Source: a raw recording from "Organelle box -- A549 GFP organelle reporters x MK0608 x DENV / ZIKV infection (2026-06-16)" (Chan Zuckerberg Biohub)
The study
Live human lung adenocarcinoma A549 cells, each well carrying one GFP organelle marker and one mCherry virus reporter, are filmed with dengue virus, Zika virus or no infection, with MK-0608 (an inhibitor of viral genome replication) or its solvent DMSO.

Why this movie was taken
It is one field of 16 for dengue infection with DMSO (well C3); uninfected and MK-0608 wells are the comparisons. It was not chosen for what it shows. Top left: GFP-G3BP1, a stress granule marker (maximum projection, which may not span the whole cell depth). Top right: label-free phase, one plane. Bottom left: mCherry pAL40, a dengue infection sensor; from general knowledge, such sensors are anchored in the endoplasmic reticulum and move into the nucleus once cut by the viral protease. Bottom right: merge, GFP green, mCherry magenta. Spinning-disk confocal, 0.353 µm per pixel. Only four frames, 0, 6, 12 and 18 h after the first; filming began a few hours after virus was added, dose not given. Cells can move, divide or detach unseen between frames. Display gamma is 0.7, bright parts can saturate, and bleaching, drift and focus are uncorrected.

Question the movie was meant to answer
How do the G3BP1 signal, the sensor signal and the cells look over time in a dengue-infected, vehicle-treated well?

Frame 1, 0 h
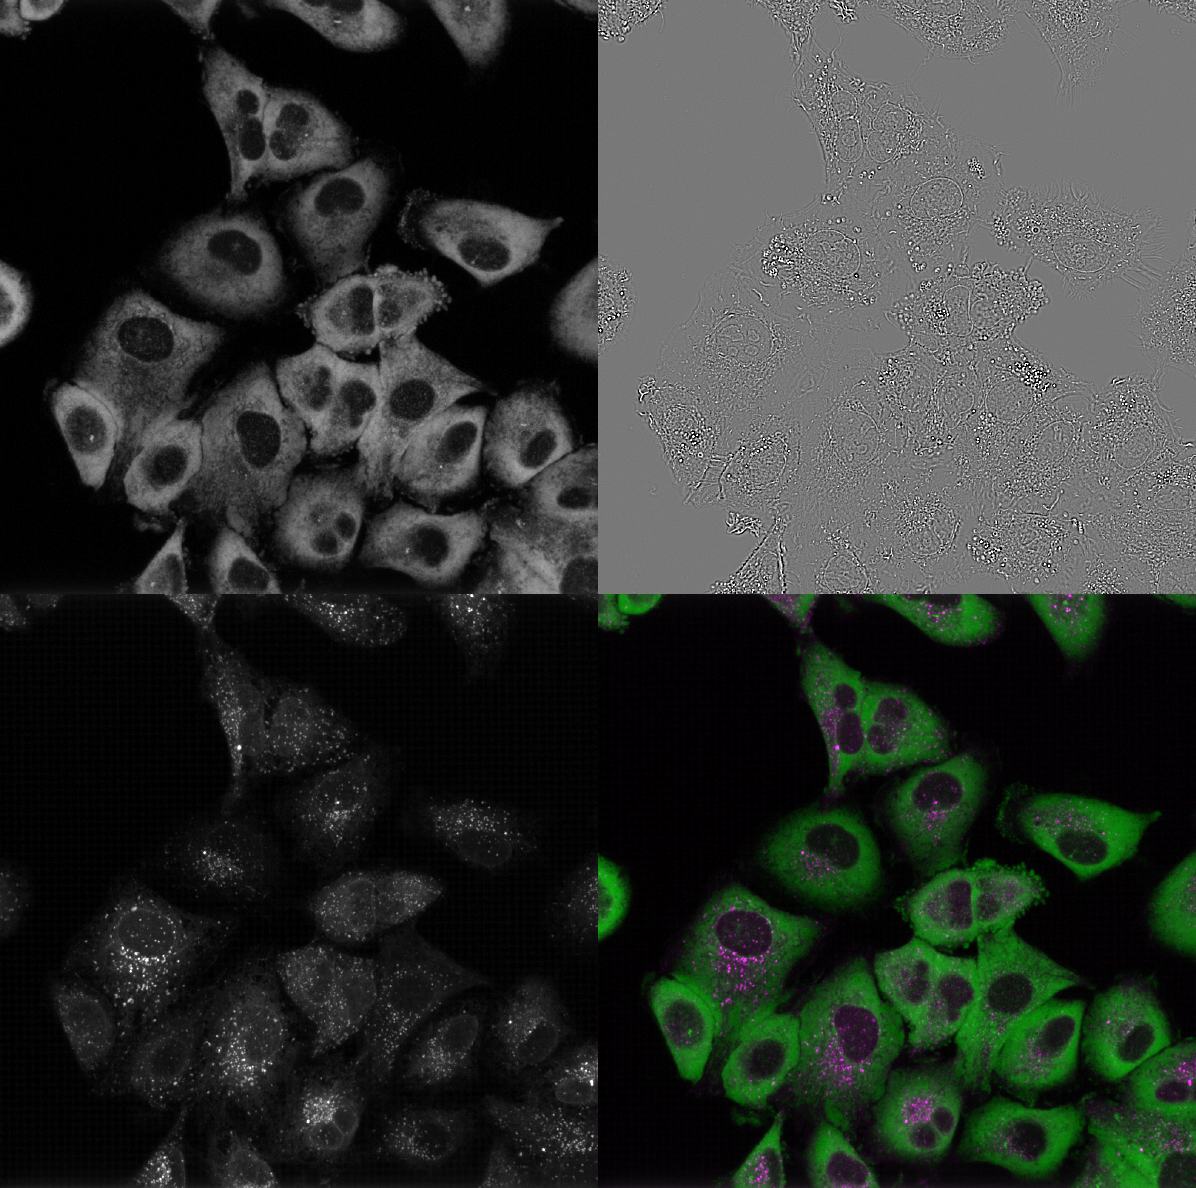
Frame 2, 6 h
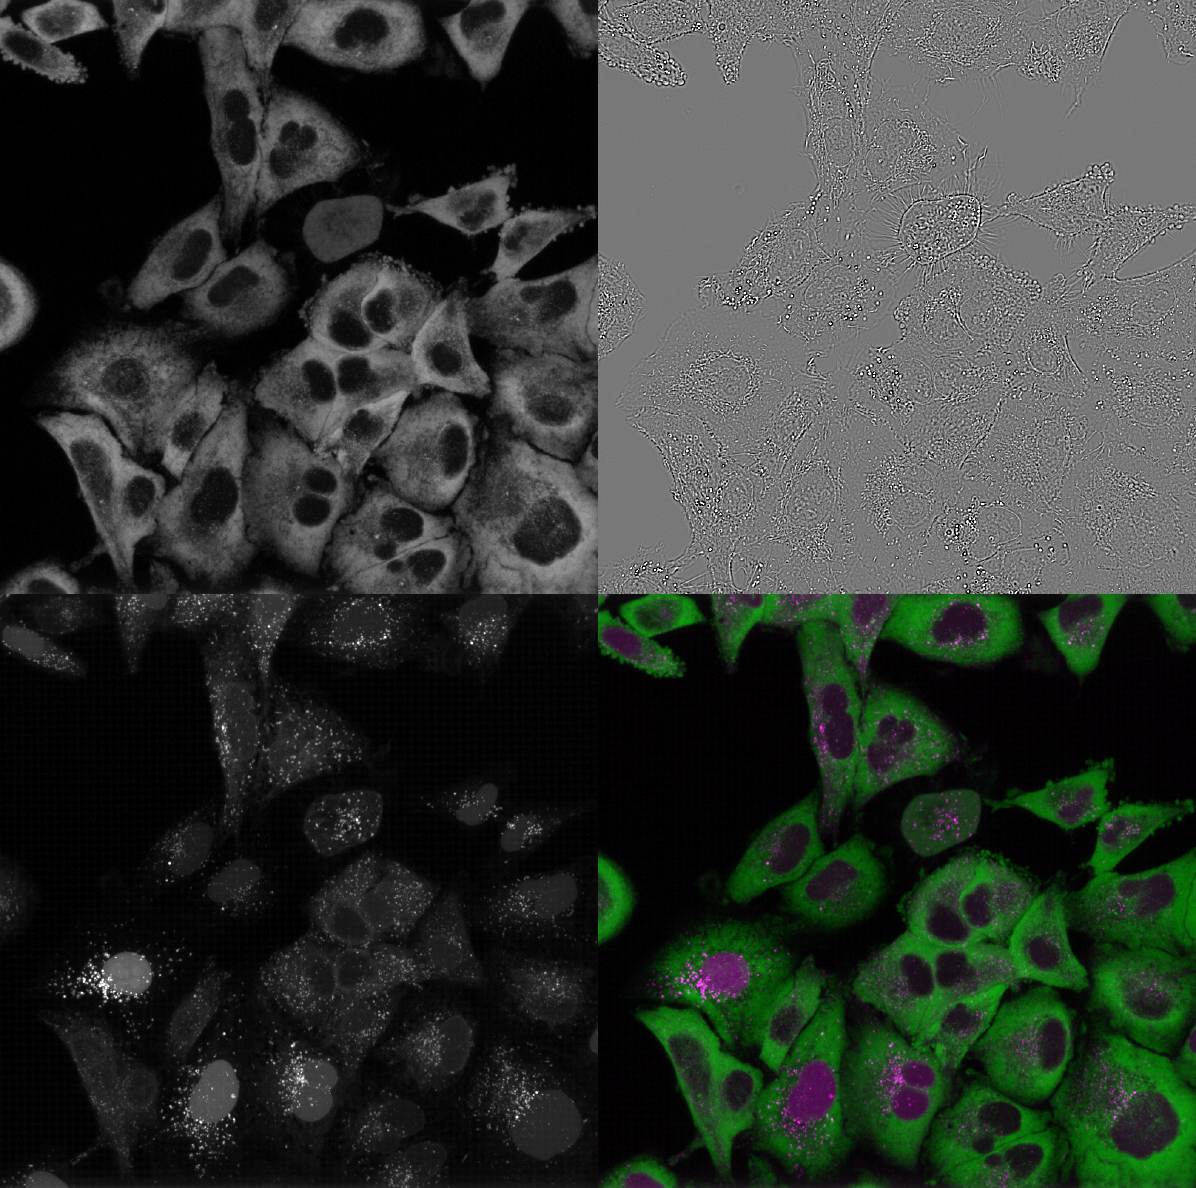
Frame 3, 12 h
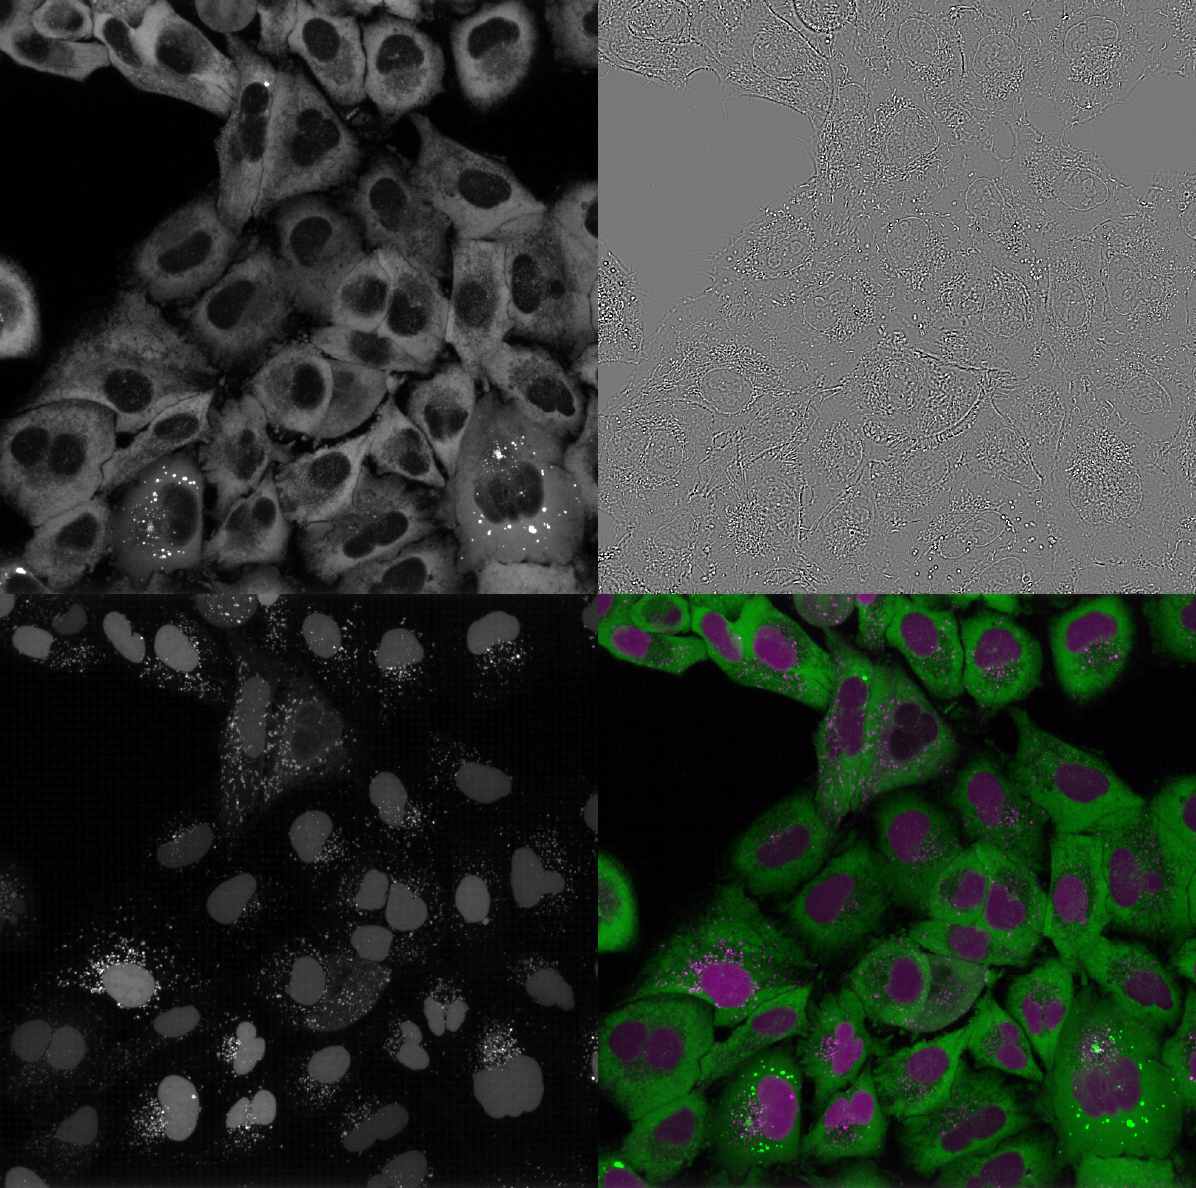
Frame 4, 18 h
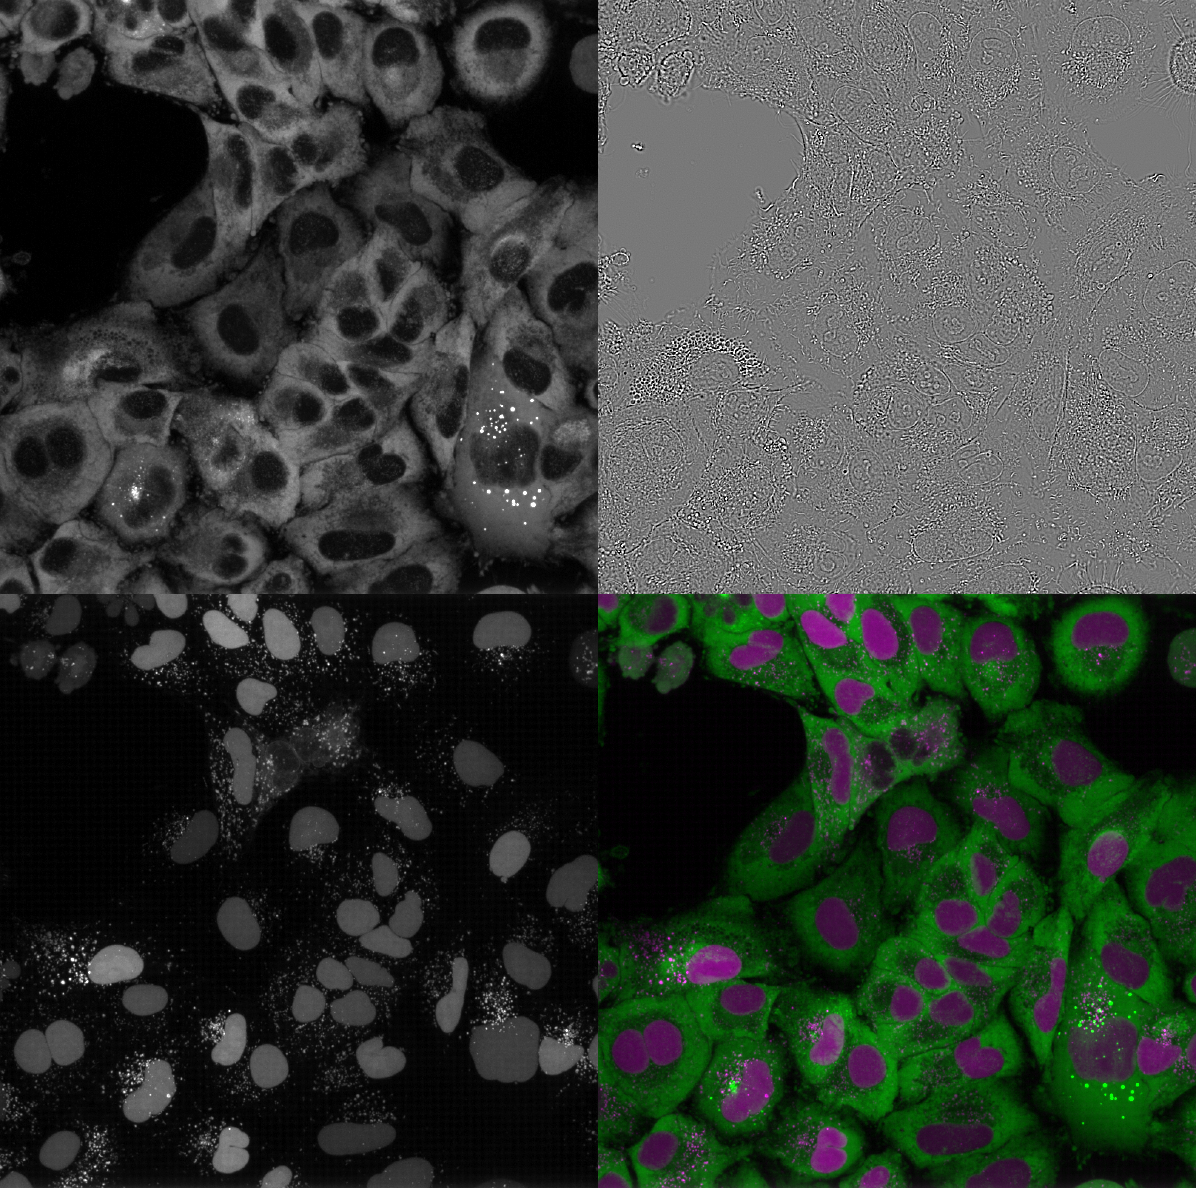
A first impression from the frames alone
A cell with multiple or lobed nuclei keeps sensor in its cytoplasm and dark nuclei through 18 h, beside a neighbour that converts late. By 18 h about nine in ten measured nuclei hold the sensor, but this cell's nuclei stay dark. It clearly expresses the sensor, so absence of reporter is not the explanation. Its neighbour also lags and brightens only by 18 h. The two may be sisters sharing an inherited state (inference; no division was seen). Possible causes are escape from entry, an early antiviral response, poor viral translation, or failed import through abnormal nuclear envelopes. The cell also has a retracted, knobbed margin at 18 h, so a sick or non-permissive cell is possible.

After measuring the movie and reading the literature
Rare cells keep the dengue sensor uncut
In a dengue-infected well, about 18 of 238 counted objects in four fields had not switched on an infection sensor after 18 hours of filming, and lumpy nuclei do not by themselves prevent switching, because at least one cell with lumpy nuclei switched on late.

What made this cell stay dark was not tested: there is no viral stain, no lineage and no film after 18 h. That it stayed dark is clear. In a field where most nuclei hold the mCherry sensor by 18 h, one triangular cell beside the gap has 56 units of nuclear signal against a field median of 158. Its nuclear-to-cytoplasmic ratio at 12 and 18 h (0.83, 0.92) lies within that of ten uninfected nuclei (0.55-1.05). At 0 and 6 h it was higher (1.72, 1.40), with rough outlines. The sensor shows nuclear rims and a haze, resembling the uninfected field. Projection cannot empty a filled nucleus, and bright nuclei share the frame.

Two parts of the first report need correction. The neighbour is already converted at 12 h, brighter than 39% of segmented objects, and brighter than 67% at 18 h. And the cell is probably two by 18 h: phase shows a line between the nuclear groups. Division is inferred; GFP shows no clear gap, and a neighbour could have moved in.

Abnormal nuclei do not by themselves block conversion. In C_3_6 a multilobed cell with sharp rims at 12 h is filled at 18 h, and the target's own neighbour has a two-lobed nucleus that fills. Whether lobing is commoner among unconverted cells was not scored. The rims suggest that the sensor is still anchored, not cut and excluded.

Unconverted-looking cells occur in four of four infected fields, all one well: about 18 of 238 objects. Nine of the 18 have uninfected-like ratios; nine are at 1.12-2.02 and may be partly converted. The economical reading is a minority not infected, infected late, or replicating slowly. Unsynchronised, heterogeneous dengue infection is published (PMC5826272), and a similar sensor in U2OS cells starts to move at about 8 h and reaches half maximum at about 14 h (PMC9640912). The record reports no result.

One weak lead remains. Unconverted cells adjoin one another more than chance predicts: 10 joins against 3.1, p about 0.001 pooled, but 0.21 in one of three testable fields. The test was post hoc, cells were picked by eye, and it was not repeated on the strict nine. Ancestry, a clonal sensor defect, density or uneven virus could each produce it. Frequent imaging with lineage tracking, then staining for viral protein, would separate them. The finding is real but ordinary; its offered mechanisms are contradicted in part or untestable here.

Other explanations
1. Import defect through abnormal nuclei, about 4% for this cell. Test needed: lobing scored blind in unconverted and converted cells; not run, so enrichment is untested. Against it as a general cause: 1 clear multilobed cell filled between 12 and 18 h, the target's neighbour with a two-lobed nucleus filled, and 50 of 180 converted objects had solidity below 0.9, a figure inflated by touching nuclei. Rims plus haze also suggest anchored sensor. 
2. Cell-intrinsic resistance or early antiviral state, about 10%: fits the clustering; no marker or lineage. 
3. Mutant or poorly cleaved sensor, about 4%: would cluster if clonal; untested. Sensor absence is excluded. 
4. Sick or dying cell, about 2%: no collapse by 18 h and division is likely; knobbed margins also occur on another cell at 0 h. 
5. Projection, display or focus. The record says GFP is a maximum projection and does not state this for mCherry. Projecting ER over a nucleus could raise an apparent nuclear signal, but not empty a filled nucleus; a single plane could miss a nucleus, but its rim is visible here. Gamma was inverted before measuring. Bright nuclei lie beside it in the same frame. Very unlikely. Six-hour sampling does limit identity and division calls: division of the target is about 70%, against a neighbour moving in.

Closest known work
Nearest: PMC9640912 (opened at passages). ER-anchored, protease-released nuclear reporter filmed in dengue-infected U2OS cells; nuclear signal starts at about 8 h and reaches half maximum at about 14 h on average; mock cells show no increase. Same sensor logic and time scale. Passages read do not describe clustered non-converting cells or nuclear shape. 
PMC5826272 (opened at passages): single-cell RNA of dengue and Zika in Huh7 cells; extreme heterogeneity, unsynchronised replication, virus-negative cells in infected cultures at early times, none recovered late. Same conclusion of variable infection; no imaging, neighbours or lineage. 
PMC5671993 (not opened; abstract): HSV-1 gene-expression onset varies by more than 3 h. 
PMC5697845 (not opened; abstract): another dengue protease translocation sensor. 
Left as new: only the unproven adjacency of unconverted cells, which I did not find in print in ten searches or fewer.

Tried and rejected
Import failure as a general effect of lobed nuclei: contradicted by at least 1 clear case; enrichment of lobing not tested. Neighbour as late converter: not supported. Death of the target: not supported. Display artefact: rejected. Measurements against my reading: target ratios 1.72 and 1.40 at 0 and 6 h; 9 of 18 unconverted-looking cells at 1.12-2.02, above the uninfected maximum of 1.05; clustering p 0.21 in C_3_15. Four other intermediate nuclei (2.88-5.99) were not counted as unconverted. GFP-hole outlines are rough, and watershed totals may split or merge lobed nuclei. Search 35 found no report of multinucleate cells resisting flavivirus.

